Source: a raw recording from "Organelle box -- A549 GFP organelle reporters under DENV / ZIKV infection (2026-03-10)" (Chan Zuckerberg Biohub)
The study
Live human A549 lung adenocarcinoma cells, each well carrying one GFP-tagged organelle marker, were imaged in 3D every 6 h on a spinning-disk confocal: uninfected (two wells), Dengue-infected or Zika-infected.

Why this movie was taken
It is one of 16 G3BP1 fields from the Zika well (D5), in a collection comparing organelle markers across conditions; nobody chose it for what it shows. Left panel: GFP-tagged G3BP1, a marker for stress granules, as a maximum projection that may not span the cells' whole depth, reduced in size, gamma 0.7; the brightest parts can saturate. Right panel: label-free phase of the same field, one plane, reconstructed from brightfield. Scale 0.353 µm per pixel. Only 4 frames, at 0, 6, 12 and 18 h after the first; virus was added a few hours before filming, exact delay and dose not given. No channel reports which cells are infected. Cells can move, divide or detach unseen between frames. Contrast is fixed across this marker's movies; bleaching, drift and focus are uncorrected. Fields of one well may overlap and are not independent replicates.

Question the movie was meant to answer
Does the distribution or brightness of G3BP1, or the cells' appearance in phase, change over 18 h in the Zika-infected well, and how do cells differ from one another?

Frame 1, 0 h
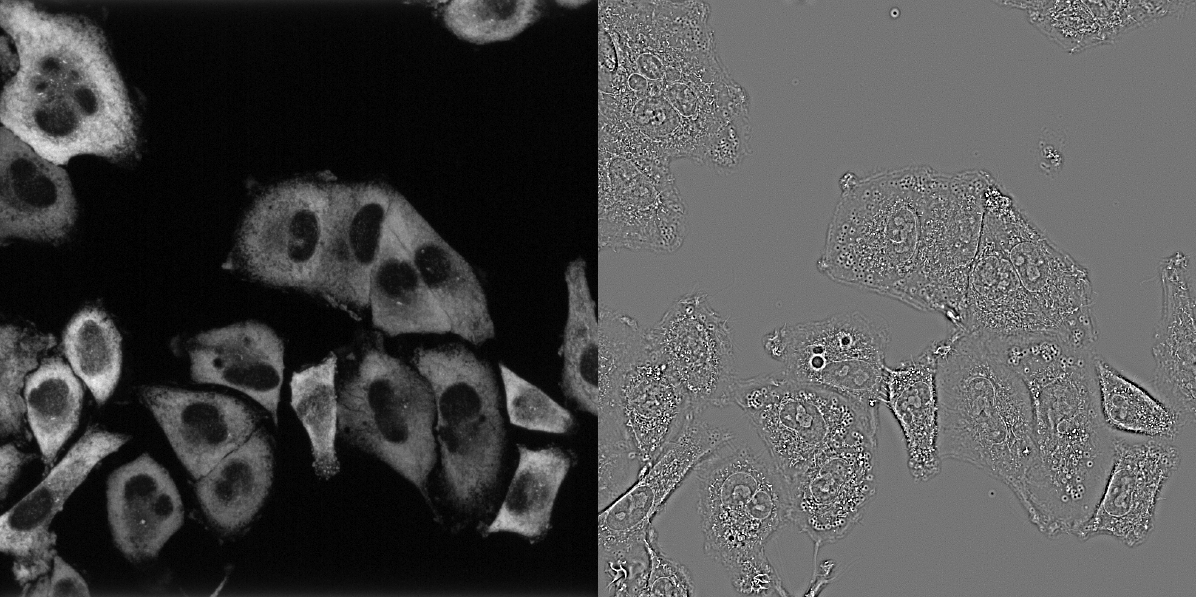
G3BP1 is in its resting state here: it fills the cytoplasm of these A549 cells almost evenly and is largely kept out of their nuclei. G3BP1 is an RNA-binding protein. When stress, for example PKR sensing viral double-stranded RNA, stalls translation initiation, untranslated mRNAs spill off ribosomes and G3BP1 condenses with them into stress granules. Zika copies its RNA on remodelled ER membranes. In other work it often blocks granule assembly and uses G3BP1 to support replication, so a diffuse signal cannot by itself tell an infected cell from an uninfected one. The experiment asks which way this balance goes over 18 h.

A few cells carry scattered fine puncta, too small and sparse to indicate a full stress response; they could be minor RNA–protein assemblies or background. Small, compact cells look brighter than broad, flattened ones, probably because of thickness as well as expression level. The bright cell at the upper-left edge has several dark, nucleus-like compartments, suggesting a multinucleated or lobed nucleus. In phase, most cells are spread and attached, with clear nucleoli and many cytoplasmic granules, probably lipid droplets and vesicles. One cell holds large refractile bodies, at least one of which appears to exclude G3BP1. Such vacuoles are not specific to infection, and there is no widespread rounding or death yet.

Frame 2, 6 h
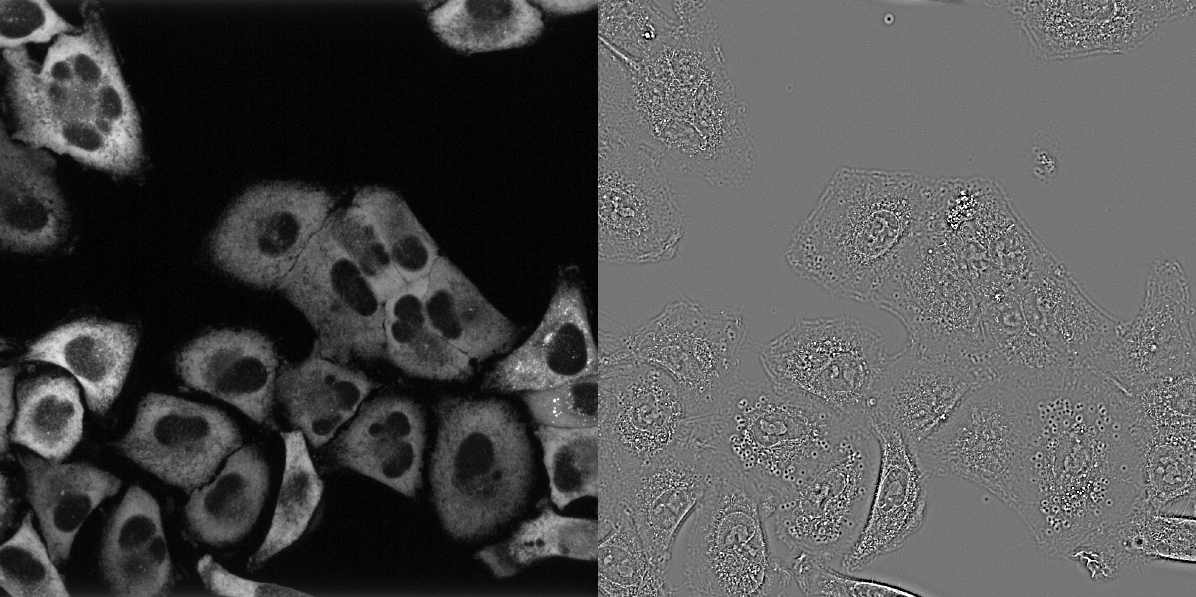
G3BP1 has begun to condense, but only in two neighbouring cells at the right edge. One is peppered with fine puncta and has a denser patch beside its nucleus; the other holds a small group of brighter, discrete foci, up to about a micrometre across, with finer dots near its nucleus. The second fits small stress granules, probably from stalled translation, but G3BP1 alone cannot settle that: in other work, A549 cells with intact RNase L answer double-stranded RNA with smaller, rounder G3BP1 bodies that form during RNase L-driven mRNA decay instead (PMC10830107). The first could be early assembly or G3BP1 gathered around another structure. Viral RNA sensing could drive either kind of body, but neither cell is known to be infected and both remain attached.

Most other cells keep G3BP1 diffuse, so the response is cell by cell. They have also moved and packed together, making individual identities uncertain across six hours. The bright upper-left cell still has several nuclear compartments, and lobed or multiple nuclei, already present in a few other cells at 0 h, are now easier to find; uninfected cells have them too, so they are no sign of infection. One broad cell carries conspicuous round droplets or vacuoles around its nucleus in phase, yet its G3BP1 stays diffuse: the two changes need not go together.

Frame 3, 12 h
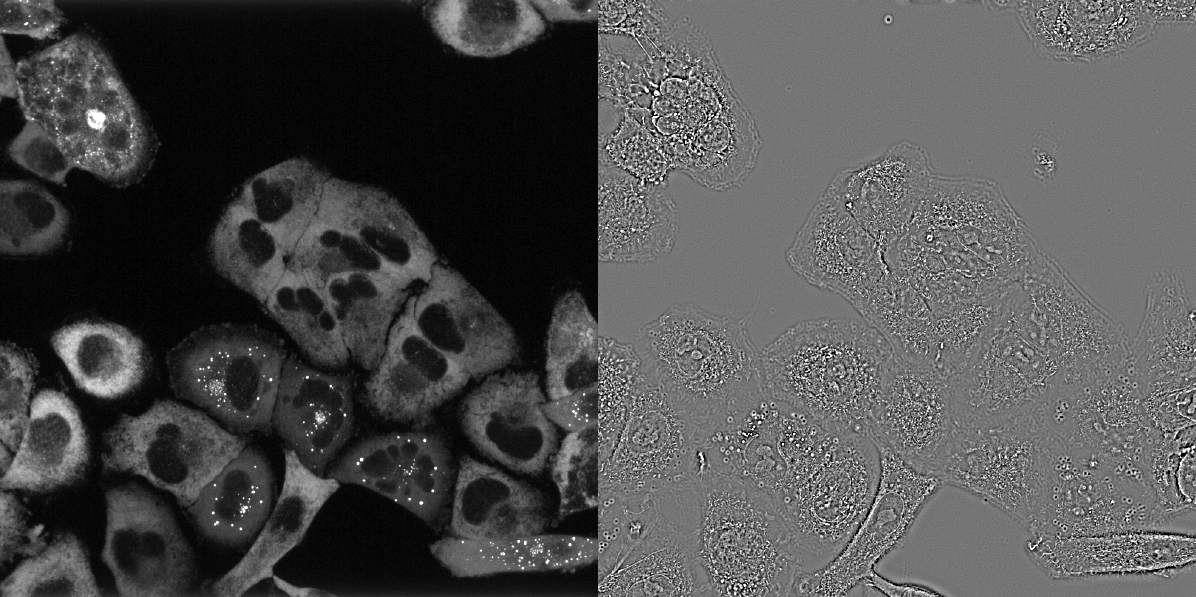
G3BP1 condensation has spread. Four cells in the lower centre, likely the same ones that held diffuse G3BP1 at 6 h, now carry about 20 to 50 sharp round foci each, mostly under a micrometre or so, some scattered and some clustered beside or between the nuclear lobes. The elongated cell at lower right has them too, and the right-edge cell has kept its foci. G3BP1 between the foci has dimmed in all four, by roughly a tenth to a third since 6 h, while a diffuse neighbour has not, consistent with recruitment from the soluble pool. These cells stay spread in phase. Stress granules from PKR-driven translation arrest are plausible; so are RNase L-dependent bodies, which are small, round and G3BP1-positive. Infection is unmarked.

In one responder the nucleus, three-lobed at 6 h, now shows about eight compartments ringed around a central group of foci. Another responder has a single smooth nucleus, so fragmentation is not required.

The multinucleated upper-left cell differs: many puncta surround an irregular G3BP1 mass about 7 µm across, and its nuclei stand out sharply in phase, suggesting aggregation or severe stress. At the right edge a cell without foci has G3BP1 broken up by large dark spaces and strong phase relief, so it may be vacuolating or rounding. The finely peppered cell now looks nearly diffuse, if it is the same cell, weakening the early-assembly reading.

The large central cluster stays diffuse. Some diffuse cells have indented nuclei beside G3BP1-poor patches. Flaviviruses gather remodelled ER beside the nucleus (PMC10754076), which could do this, but so could other crowded organelles.

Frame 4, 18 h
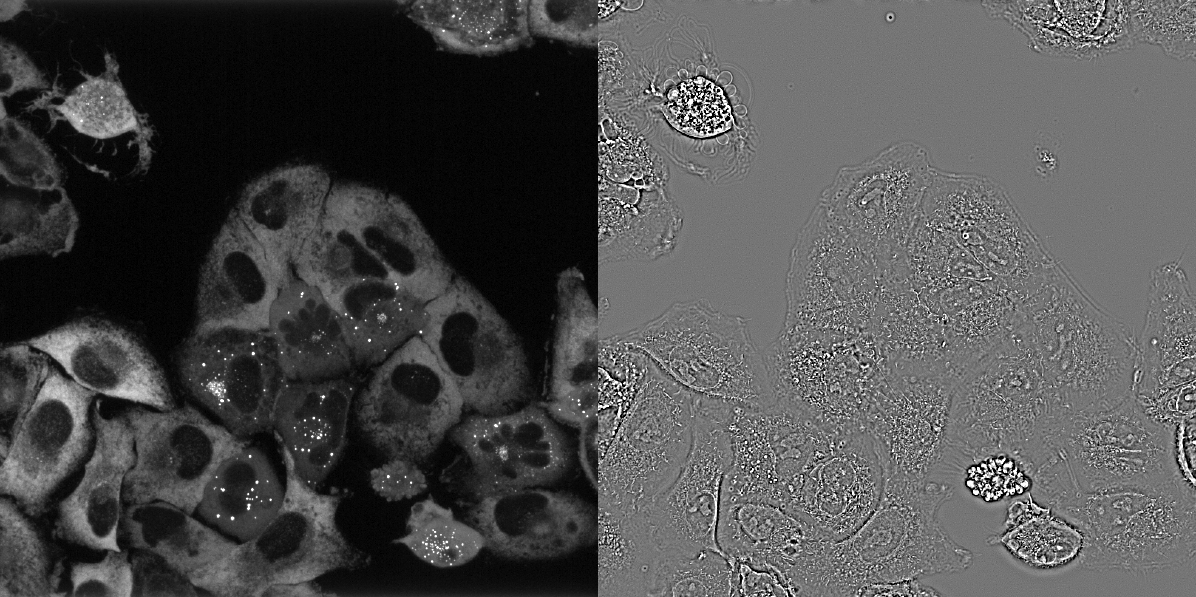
G3BP1 condensation has reached the central cluster: two neighbouring cells there, diffuse at 12 h, now hold sharp foci, and a cell at the top edge has gained fine puncta. One of the central pair has gone from about three nuclear lobes to a rosette of seven or eight; the other has a single crescent nucleus. A cell with a many-lobed nucleus near the right edge also carries foci, probably a newly responding cell, or else a 12 h responder that has crawled about 40 µm. Three of the lower-centre responders keep their foci. In one, the foci gather more tightly beside the nucleus while the surrounding G3BP1 dims by about a quarter, consistent with continued recruitment, though less synthesis or bleaching could contribute. Sustained stress would explain the persistence, but six-hour gaps cannot exclude disassembly and reassembly.

Some cells are now failing, with and without earlier sharp foci. The fourth lower-centre responder is no longer recognisable in place; where it lay is a blebbed, apoptotic-looking body about 18 µm across that still contains G3BP1 foci and has retraction fibres around it, so that cell most likely died. Beside it a cell with many foci has rounded up, probably the formerly elongated one. The multinucleated upper-left cell has collapsed from about 1,700 to 500 µm² of G3BP1-bright area, becoming a blebbing, vesicle-filled body trailing retraction fibres, and its G3BP1 mass is gone; this supports severe stress, probably leading to death. Its left-edge neighbours show large clear vacuoles in phase but no sharp foci. Other granule-bearing cells remain spread, so foci do not mean imminent death, and the bright lower-left cells stay mostly diffuse. Zika sensing remains plausible but unproven.

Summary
G3BP1 is a soluble cytoplasmic RNA-binding protein that condenses with untranslated mRNA into stress granules when translation initiation stalls. Infected cells can trigger this through PKR sensing viral RNA, while Zika often suppresses it: about 10% of infected Huh7 cells had granules at 24 h in one study (PMC6613768). A549 cells add an alternative, because double-stranded RNA makes them form small round RNase L-dependent bodies that also contain G3BP1 (PMC10830107). The small round foci here could be either. At 0 h these cells held G3BP1 almost evenly, with only rare fine puncta. By 6 h one or two neighbouring cells at the right edge showed condensation. By 12 h four lower-centre cells, an elongated cell and a right-edge cell carried sharp foci, with dimmer G3BP1 between them, consistent with recruitment from the soluble pool. By 18 h two cells of the previously diffuse central cluster and probably a lobed-nucleus cell nearer the right edge had joined them, and a top-edge cell had gained fine puncta.

Three of the four lower-centre responders kept their foci and stayed spread; the fourth most likely became a blebbed, apoptotic-looking body that still held foci, and a rounded cell beside it was full of them. A multinucleated cell formed puncta and a G3BP1 mass about 7 µm across at 12 h, then collapsed by 18 h. Many cells never condensed G3BP1.

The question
Partly answered. G3BP1 distribution clearly changes: nearly diffuse everywhere at 0 h, foci in one or two cells at 6 h, and in a substantial minority at 12 and 18 h. Foci also rose in two other Zika-well fields, but in none of three uninfected fields from two wells, so the change goes with the Zika well rather than with time in culture. Typical G3BP1 brightness falls by about 20% over 18 h, but uninfected fields fall by 3 to 20%, so this is not specific to infection. Cytoplasm between foci does dim more than in a diffuse neighbour. In phase, most cells stay spread; vacuoles vary from cell to cell, and clear collapse, rounding and blebbing appear at 18 h.

Cells differ strongly in timing, focus arrangement and survival. The movie cannot show that Zika causes this in any given cell, because infection is unmarked, fields of one well are not independent, and six-hour gaps leave some identities uncertain.

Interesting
1. Nuclear fragmentation accompanies foci in some cells. One lower-centre nucleus went from three to about eight compartments, and one in the central cluster from about three to seven or eight, over the same intervals in which foci appeared. Perinuclear viral factories could deform nuclei, but other responders have smooth single nuclei, lobed diffuse cells persist, and uninfected fields also contain lobed nuclei. Confidence: low. Test: frequent imaging with nuclear and ER markers, then NS3 or dsRNA staining, against uninfected wells.

2. Responders adjoin one another, and the new central responders lie beside earlier ones. This could reflect local viral spread, sister cells or paracrine signalling. Confidence: low, from one field. Test: spatial statistics across wells, a viral reporter, and interferon blockade.

3. High G3BP1 does not by itself drive condensation: bright lower-left cells stay mostly diffuse while dimmer cells form foci. This argues against simple overexpression and suggests differing upstream stress. Confidence: moderate. Test: eIF2α phosphorylation, puromycin labelling, and PKR and RNase L knockouts, which would also separate stress granules from RNase L-dependent bodies, with total G3BP1 measured in full volumes.

